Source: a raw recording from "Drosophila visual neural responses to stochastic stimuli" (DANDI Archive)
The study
The authors alter ion channel expression in single cell types of the fruit fly's motion-detection circuit, to ask how the timing of excitatory and inhibitory inputs relates to the speed tuning of motion detection. The direction-selective T4 cells receive excitation from Mi1 and Tm3 and inhibition from Mi4 and CT1.

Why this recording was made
It is one of many sessions imaging Mi1 neurons in control flies and in flies with slowpoke (a potassium channel) knocked down or overexpressed. This is a living female with slowpoke RNAi in Mi1 (Mi1_GC6f_sloRNAi). The single panel shows two-photon GCaMP6f fluorescence (930 nm excitation) from Mi1 neurons in the optic lobe, brighter when calcium rises. Visual stimuli were used in the session, but what was shown during this clip is not stored. The clip is an arbitrary excerpt (raw frames 4707-5486 of 11577), 0 to 59.69 s in 195 frames, each averaging 4 raw frames (about 0.31 s), so faster changes are blurred. Times assume 13 Hz; the series header says 3 Hz, taken as an error. Frames appear already motion-corrected, so jumps or black margins may occur; 1 px smoothing, fixed contrast, no bleaching correction. Horizontal stripes or uniform flicker are probably stray stimulus light. Scale and orientation are unknown. It may be uneventful.

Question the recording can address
Does Mi1 fluorescence change during the clip, and if so where, when, and together or independently across the labelled structures?

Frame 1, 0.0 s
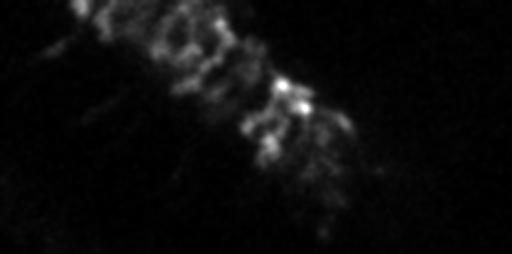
Mi1 neurons are columnar cells of the fly medulla, one per visual column, so their arbors repeat across the neuropil as a map of visual space. From other work, the photoreceptor-driven neuron L1 releases glutamate that inhibits Mi1. When a point in space brightens, L1 hyperpolarizes, Mi1 is released from inhibition and depolarizes, and calcium rises in its arbors. Mi1 then excites T4 dendrites through acetylcholine in the deep medulla. Slowpoke is a calcium-activated potassium channel that normally helps repolarize the membrane, so knocking it down could change the size or duration of Mi1 responses and thus the timing of excitation reaching T4. This clip alone, without a control, cannot show that effect.

Here the Mi1 arbors form an oblique band of knotted, looping processes, probably one medulla layer cut through several neighbouring columns. Faint thin strands leaving the band are probably axon segments joining layers. GCaMP6f is brightest in two compact swellings, probably varicosities, on one edge of the band, and dimmer in the arbors around them. A single frame cannot separate high calcium from greater GCaMP6f content, thicker processes or better focus, so these spots are not yet evidence of activity. Later changes will show whether columns respond together or separately.

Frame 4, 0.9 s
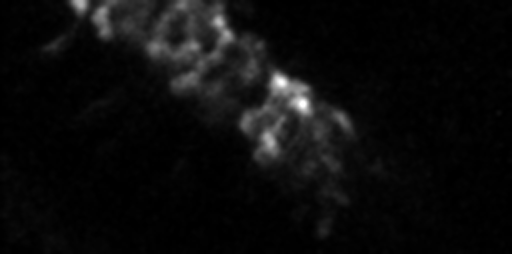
The Mi1 arbors show no shared calcium response over this first second. The two brightest swellings stay bright, and most neighbouring columns keep roughly the same relative brightness. GCaMP6f signals typically fall within several hundred milliseconds once calcium is cleared, so these swellings were probably not caught at the peak of one brief transient. Steady resting calcium, calcium held up by continuing input, or simply more indicator in a thick varicosity would all fit.

One arbor does differ. At the far end of the band from the swellings, a thick branch brightens by roughly a quarter within this second and fills out as it does so. Calcium entry could do this, but so could a branch moving into the focal plane.

Fine structure also changes elsewhere. Between the swellings and the opposite edge of the band, a thin neurite becomes more distinct while adjoining loops blur, and the whole band shifts slightly at the same time. That combination suggests the living brain moved a little through the focal plane, bringing different parts of the arbors into view, rather than individual branches switching on or off. Any later response should therefore brighten a column without its outline changing.

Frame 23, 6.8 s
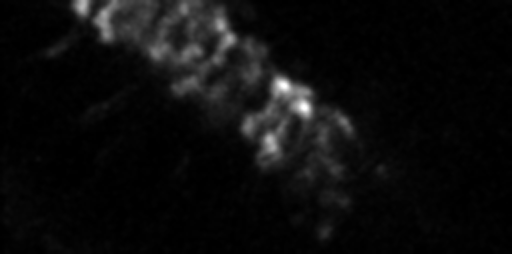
Most Mi1 arbors hold a nearly steady calcium level for about six seconds, but the thick branch at the far end of the band keeps brightening and ends about a quarter above its level at 0.9 s. The signal summed over the whole band rises by only about 6%, so this is mainly local. The branch grows fuller along its existing course, without a clear peak or decay. A slow local calcium rise is possible, but a branch drifting gradually into the focal plane would look the same.

The two swellings stay brightest throughout, which now rules out one brief transient: GCaMP6f would have dimmed several times over. A standing difference, such as higher resting calcium or more indicator in thick varicosities, is the simpler reading, though maintained input remains possible. The swellings reach the display maximum, so a modest further rise there could be hidden.

In other work, a light flash gives Mi1 a transient calcium rise that settles to a sustained plateau [PMC13211874], so a flat trace would fit a constant scene, dark or bright. Rapid flicker averaged within each frame could look similar, so silence cannot be assumed.

Loops in the arbors sharpen and soften, and a faint strand beside the band, probably an axon, becomes somewhat clearer, again as slight focal drift would produce.

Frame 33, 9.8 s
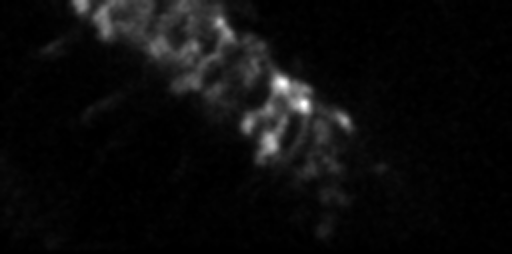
The Mi1 arbors still show no clear calcium response, either shared across the band or confined to one column. The two bright swellings and the lower knot of the same arbor keep their rank, and the columns on either side stay at similar levels.

The one candidate for a local signal is a short, arched process just beyond the swellings, which ends somewhat brighter than it began. Its rise is uneven, though, and its outline becomes more compact while the diffuse arbor beside it fades a little. Meanwhile a thin neurite linking two neighbouring columns comes into sharper view partway through, and another, curving beside the swellings, is clearest at the end. Calcium entering one Mi1 terminal should brighten a fixed shape, so tissue moving slightly through the focal plane probably explains these changes better. A small local calcium rise in the arched process cannot be excluded, and its return to baseline or recurrence with a stable outline would strengthen that case.

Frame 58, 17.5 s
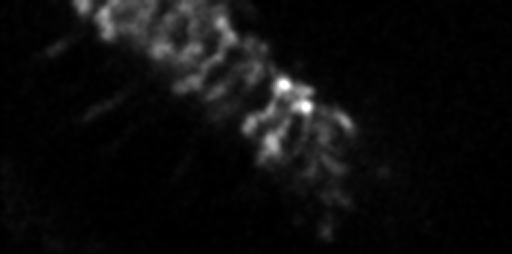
The Mi1 arbors now brighten slowly and together: the signal summed over the band climbs by nearly a tenth between 9.8 and 17.5 s, with no sharp onset and no decay. The rise is unequal. The trailing arbor beyond the swellings, the lower fringe of the adjoining column and the thick branch at the far end of the band each gain roughly a fifth, the two swellings only about 5%, although their display is at its maximum. A slow rise in resting calcium could do this. The longest axon-like strand outside the band also becomes clearer, and different branches gain very different amounts, so a gradual drift of the brain in depth, bringing more of the arbors into the focal plane, is probably the larger cause.

A faster blur and recovery rides on top. The arbors and the thin neurites linking the columns soften around 12 to 13 s and again near 16 s, then sharpen by 17.5 s. Blur shared by so many branches fits small movements of the brain.

The arched process, the earlier candidate for a local signal, dims and later brightens again. It returns as a longer arch rather than the compact spot seen before, which weakens the case for calcium entering a single Mi1 terminal. No signal is seen travelling along the axon-like strands, although conduction would be too fast to resolve here.

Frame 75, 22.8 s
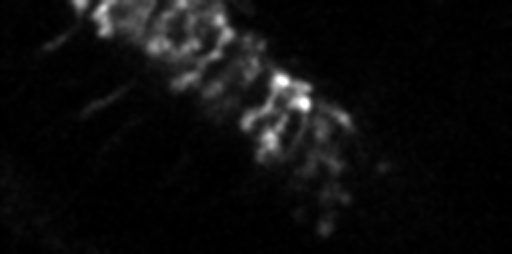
The Mi1 columns stay at a steady calcium level, with no rise shared across the band and none confined to one column. The arbors blur around 19.4 s and again near 21 to 22 s, then sharpen by 22.8 s, when the axon-like strands outside the band also become crisp. Because arbors and strands regain detail together while the two swellings and the knot keep their brightness order, repeated small movement of the brain through the focal plane remains the better explanation than calcium entry.

The sharper view shows one swelling continuing through a slender neurite toward the opposite edge of the band. This supports its being a thickening along a Mi1 branch, though one plane cannot show whether both swellings belong to the same cell. The arched process ends thinner and less bright while its neighbours are sharp, so its appearance does not follow overall focus exactly. Tilted tissue movement could cause that, and a small local calcium decline cannot be excluded.

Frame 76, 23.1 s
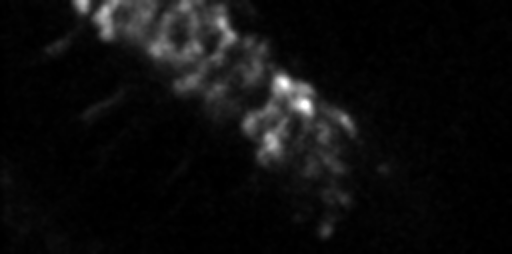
The Mi1 columns show no calcium response in this third of a second. The slender neurite running from one swelling toward the opposite edge of the band loses its crisp outline, and the fine curved branch beside the other swelling almost disappears. Arbors in the neighbouring column and the axon-like strands outside the band soften at the same time, and the band shifts slightly.

GCaMP6f could dim noticeably this quickly, so speed alone does not exclude a calcium fall. But falling calcium should dim a branch while leaving its shape intact, whereas here branches spread and merge into their surroundings. Brain movement, either through the focal plane or during the four averaged raw frames, fits better. The two swellings remain brightest, probably because thick varicosities stay partly in focus when thin neurites leave it. The arched process stays about as bright as before, so its earlier decline does not continue.

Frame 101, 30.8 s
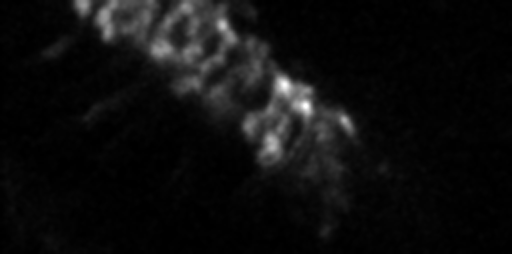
The Mi1 arbors change little as a whole, but individual parts of the band now move in opposite directions. Beyond the swellings, the trailing arbor and its small terminal spot hold until about 27 s, then lose roughly a quarter of their signal and much of their knotted texture by 30.8 s. Meanwhile the lower fringe of the adjoining column gains nearly a fifth, becoming a broader haze, and the loop beyond it about a tenth. The arched process becomes a brighter, more compact spot at the end, and fine strands appear between the trailing arbor and the knot.

Opposite changes in neighbouring branches could mean independent calcium signals. However, outlines change as well as brightness, and a neurite in the adjoining column grows crisper from about 28 s. A slight tilt or depth change of the brain, replacing one set of branches with another, is probably the better explanation.

The swelling nearer the arched process also dims by about 6% after 28.3 s, with a partial recovery near 30.2 s, while its partner shows no lasting fall. This makes it less steady than earlier notes suggested. A small local calcium fall is possible, but the bridge between the two swellings changes shape at the same time, again favouring movement.

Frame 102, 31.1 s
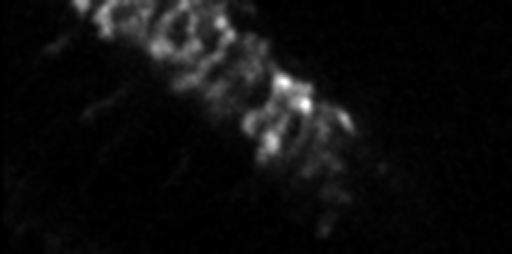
The Mi1 columns show no clear calcium response in this third of a second; a slightly different slice through the same arbors probably comes into view. In the column next to the swellings, separate patches join into one beaded neurite running obliquely across much of the band. The axon-like strand outside the band sharpens too. Meanwhile the small loop at the tip of the knot loses its closed outline, leaving a compact spot with a short tail. Calcium entry would brighten a branch without redrawing its path, so brain movement fits better.

Both swellings look slightly brighter and broader, including the one nearer the arched process. Its earlier dimming therefore does not progress, which weakens the case for a sustained local calcium fall. A small shared rise in the two swellings remains possible, but the surrounding arbors do not brighten with them, and one frame is too little to separate it from refocusing.

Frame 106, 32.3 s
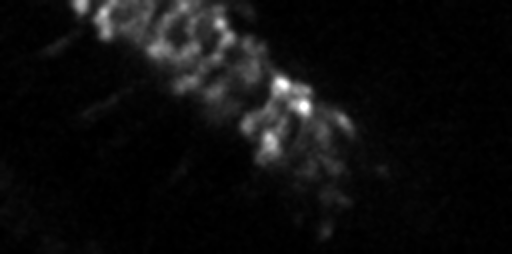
The Mi1 columns show no convincing calcium response over this second; their thin branches come into view and fade again while the thick varicosities hold steady. The neurite descending from one swelling, the short branch rising from the knot and the fine curved branch beside the other swelling are all crisp at 31.4 to 31.7 s, then blur by 32.3 s. The beaded neurite in the adjoining column stays continuous until about 32.0 s, then breaks back into patches. Calcium decay could dim thin branches this fast, but here they also lose their edges, so small brain movement through the focal plane remains the better explanation.

Both swellings stay bright throughout, including the one that dimmed after 28.3 s, so that dimming was reversible. The slight brightening noted at 31.1 s does not decay like a single brief transient, although the near-maximal display could hide small changes. The arched process ends a little softer and dimmer, in step with the general loss of detail, and gives no sign of acting independently.

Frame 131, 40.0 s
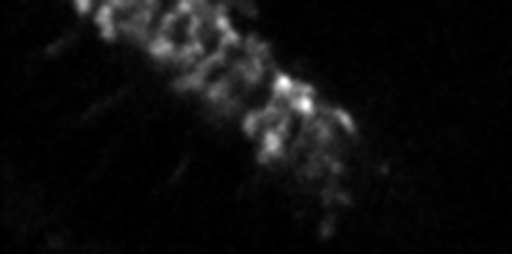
The trailing Mi1 arbor recovers: its signal, lowest at 30.8 s, climbs back by about 35 s to slightly above its level before the fade, and its terminal spot returns with it, while the two swellings barely change. Its texture comes back as well as its brightness, so the earlier fading was reversible and probably came from the arbor leaving and re-entering the focal plane; a reversible calcium fall in that column cannot be excluded.

Elsewhere the slow brightening continues. The signal summed over the band gains about 4% between 32.3 and 40.0 s, and the lower fringe of the adjoining column about a tenth. No part of the band shows a sharp rise and decay. The two swellings and the knot keep their brightness order.

The beaded neurite in the adjoining column weakens and re-forms several times, each time along much the same path seen at 31.1 s. Repeated calcium entry could brighten it, but by 40.0 s a short axon-like strand outside the band has sharpened while a longer one has faded. The brain is probably moving between nearby planes, exposing the same branch repeatedly.

The arched process gains about a fifth and ends brighter and longer. Because its outline changes too, a local calcium rise remains possible but unsupported.

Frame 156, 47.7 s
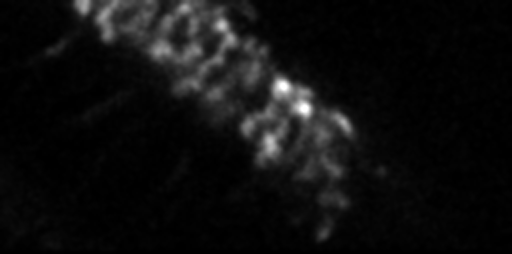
The trailing Mi1 arbor now brightens more than any other part of the band: its outer segment and terminal spot gain 40 to 50% between 40.0 and 47.7 s, mostly after 45 s, while the signal summed over the band gains only about 3%. The branches stay in place and become more knotted. This is the clearest local rise so far. Calcium entering that column could cause it, but the slow climb and the added texture also fit the arbor coming further into the focal plane.

The swelling farther from the arched process shows a modest hump, up by about a tenth around 44 s and then sliding back, while its partner shows no matching peak. Its bright core is at the display maximum, so the hump's true size is uncertain, and a small change of focus could produce it. The arched process keeps its long form, dims slightly after 40 s and brightens by about a sixth just before 47.7 s. Its rise overlaps the trailing arbor's but is much shorter.

Thin processes again come and go. By 42.5 s the neurite descending from one swelling and the fine curved branch beside the other are crisp, while the short axon-like strand outside the band has nearly vanished; that strand returns at 43.7 to 45.2 s, then fades again. This partial exchange fits the brain moving between nearby planes.

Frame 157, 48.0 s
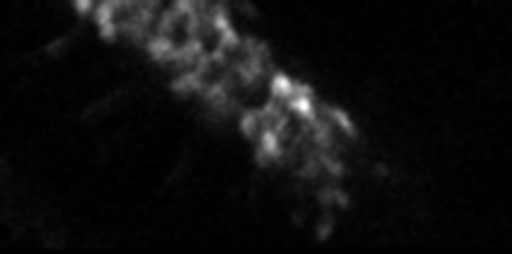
The Mi1 columns show no convincing calcium response in this third of a second; their branches smear while the summed signal stays the same. The beaded neurite in the adjoining column breaks into softer patches, and the trailing arbor's terminal spot blurs, but the trailing arbor as a whole loses no brightness, so its recent rise is not reversing. The whole band also moves slightly. Falling calcium would remove signal, whereas here the signal is only spread out, so brain movement explains the change.

The swelling farther from the arched process loses some peak brightness and spreads, with no loss in its total, while its partner stays bright and gains a short tail along its lower side. The knot narrows, yet the short branch rising from it stays distinct. Such mixed changes fit a small tilt, a depth change or movement within the averaged raw frames. The total signal gives no support to a calcium fall in the first swelling. The arched process becomes slightly thinner and about 8% dimmer along the same path, no more than its earlier fluctuations.

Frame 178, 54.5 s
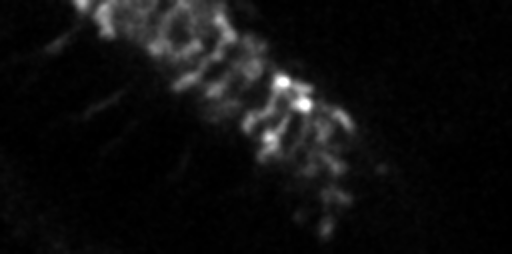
Two neighbouring Mi1 branches part company early in this interval. The trailing arbor goes on brightening to a peak at about 49 s, with its outer segment close to a fifth above 48.0 s, then eases back. The arched process next to it loses about a sixth by 48.6 s, stays low for some seconds, and recovers only in part. Independent calcium signals in two columns would look like this. A tilt carrying one branch into focus and the other out would too, and the arch also becomes thinner as it dims, so the movie cannot decide.

The signal summed over the band stays level throughout, while its detail comes and goes. The arbors soften near 48.9 and 50.2 s, sharpen at 51.1 to 51.4 s, then smear abruptly at 51.7 to 52.0 s, when even the swellings stretch out and the band jumps sideways and back. Detail returns from 52.3 s and the arbors are crisp again at 54.5 s. Loss of detail without loss of signal points to movement of the brain.

The swelling that spread at 48.0 s is weakest near 48.9 s and is compact and bright at the end, although its near-maximal display limits what can be judged.

In the sharp view at 54.5 s, one swelling's neurite reaches the band's opposite edge, while the knot's branch rises toward the other swelling. The axon-like strands run across the band's long axis, which supports their being columnar Mi1 axons linking medulla layers. No signal is seen travelling along them.

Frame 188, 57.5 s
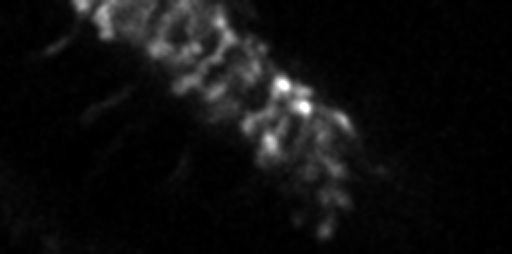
The outermost Mi1 branches brighten again at the end of these three seconds. The outer segment of the trailing arbor dips at 55.7 s and gains about a third by 57.5 s, and the arched process gains about a sixth in the last 0.6 s, with its brightness concentrated toward its outer part. This time the two rise together rather than in opposition. A brief calcium rise shared by neighbouring branches is possible, but the arch has taken compact forms before as the view changed, and the arbors are refocusing at the same moment. The signal summed over the band gains only about 2%.

The arbors lose detail from 55.1 s, are softest around 56.3 to 56.6 s, and partly recover by 57.5 s, while both swellings stay brightest.

The recovery is uneven. The beaded neurite in the adjoining column is again continuous at 57.5 s, but the neurite descending from one swelling and the branch rising from the knot remain softer than at 54.5 s. The knot itself changes from a round spot with a hooked tail into one elongated body. Calcium signals could brighten one column and dim another, but they would not remodel an arbor within seconds, so the brain has probably settled at a slightly different depth or tilt.

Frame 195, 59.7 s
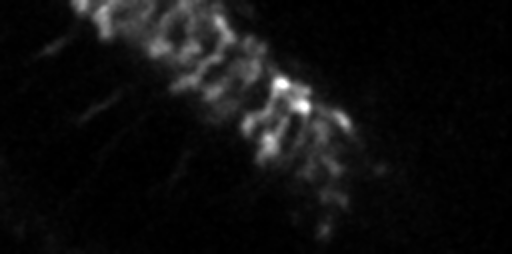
The arched process reaches its brightest of the whole clip, at about 59.1 to 59.4 s, roughly 30% above its level at 56.9 s, then slips a little by 59.7 s. Its position hardly changes, but its brightness gathers into a more compact outer spot, as it has before, so a local Mi1 calcium rise is possible and a change of focus equally so. The trailing arbor and its terminal spot instead lose about a fifth from 57.5 s, with less texture, yet stay almost twice as bright as at the start.

The other arbors soften through 58.5 s, then sharpen from 59.1 s. By 59.7 s the neurite descending from one swelling and the branch rising from the knot are crisp again, the beaded neurite in the adjoining column has rejoined along its old path, and the axon-like strands look finer.

The Mi1 arbors do not end as they began. Over the minute the signal summed over the band climbs by about 30%, with no abrupt response. A slow rise in resting calcium could contribute, but the gain ranges from under a tenth at the swellings to about twofold in the trailing arbor, so slow drift in depth is probably the main cause. In other flies of this dataset, controls and knockdowns alike, Mi1 arbors brighten and dim together about every 10 s; nothing comparable occurs here. This Mi1 population may have lacked an effective stimulus or failed to respond. The clip alone says nothing about slowpoke's effect.

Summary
Mi1 neurons carry brightness information through the columns of the fly medulla. From other work, brightening relieves Mi1 of inhibition from L1, calcium rises in its arbors, and it excites T4 through acetylcholine. Slowpoke normally helps repolarize the membrane, so its knockdown could alter the timing of that excitation.

Over 59.7 s, these Mi1 arbors showed no abrupt shared calcium response, but they did not stay constant. The signal summed over the band climbed by about 30%, fastest in the first 20 s. The gain was uneven: under a tenth at the two swellings, whose display is at its maximum, about half or more in parts of the adjoining column, and close to twofold in the outer trailing arbor. The trailing arbor lost about a quarter by 30.8 s, recovered by about 35 s, rose strongly after 45 s to a peak near 49 s, and was still almost twice its starting level at 59.7 s. Finer detail repeatedly blurred and returned, most abruptly at 52.0 s, without loss of summed signal. Brain movement explains the blurring. Slow drift in depth probably explains most of the climb, though a slow rise in resting calcium cannot be excluded.

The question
The movie answers this partly. Mi1 fluorescence does change. There is a slow rise in most of the band, strongest in the adjoining column, the trailing arbor and the arched process, and local swings that are not shared: for example, near 49 s the trailing arbor peaked while the arched process dropped by about a sixth. Tilt could produce such opposite changes, so they do not prove independent calcium signals. What is missing is clearer. In five other flies from this dataset (two controls, two with slowpoke knockdown, one with overexpression), Mi1 arbors brightened and dimmed together about every 10 s, by 13 to 54% of the mean either way (period based on the assumed 13 Hz). Here the variation at that period was about 0.2%. Because knockdown flies also show the cycle, knockdown by itself is unlikely to have abolished it; absent or badly placed stimulation, or an unresponsive eye or brain, are possible. Stimulus times, a structural reference and the swellings' true peak brightness are missing, and nothing here tests how slowpoke shapes response timing.

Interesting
1. These arbors lack the shared rhythm seen in the other flies. I am confident of the difference but not its cause: the stimulus may not have been shown, may have missed these columns, or the cells may not have responded. Presenting a full-field flash to the same plane, with logged timing, would separate these.

2. The slow climb is largest in the dimmer arbors and smallest in the swellings. Drift in depth is likelier than rising calcium, partly because strands outside the band came and went on different schedules. A calcium-insensitive red marker in the same cells, imaged as a volume, would decide.

3. The arched process and the trailing arbor sometimes move oppositely (30.8 and 49 s) and sometimes together (57.5 s). This could be independent calcium signals in neighbouring columns, but tilt is at least as likely, so confidence is low. Fast volumetric imaging with a red reference and repeated local light flashes would test it.

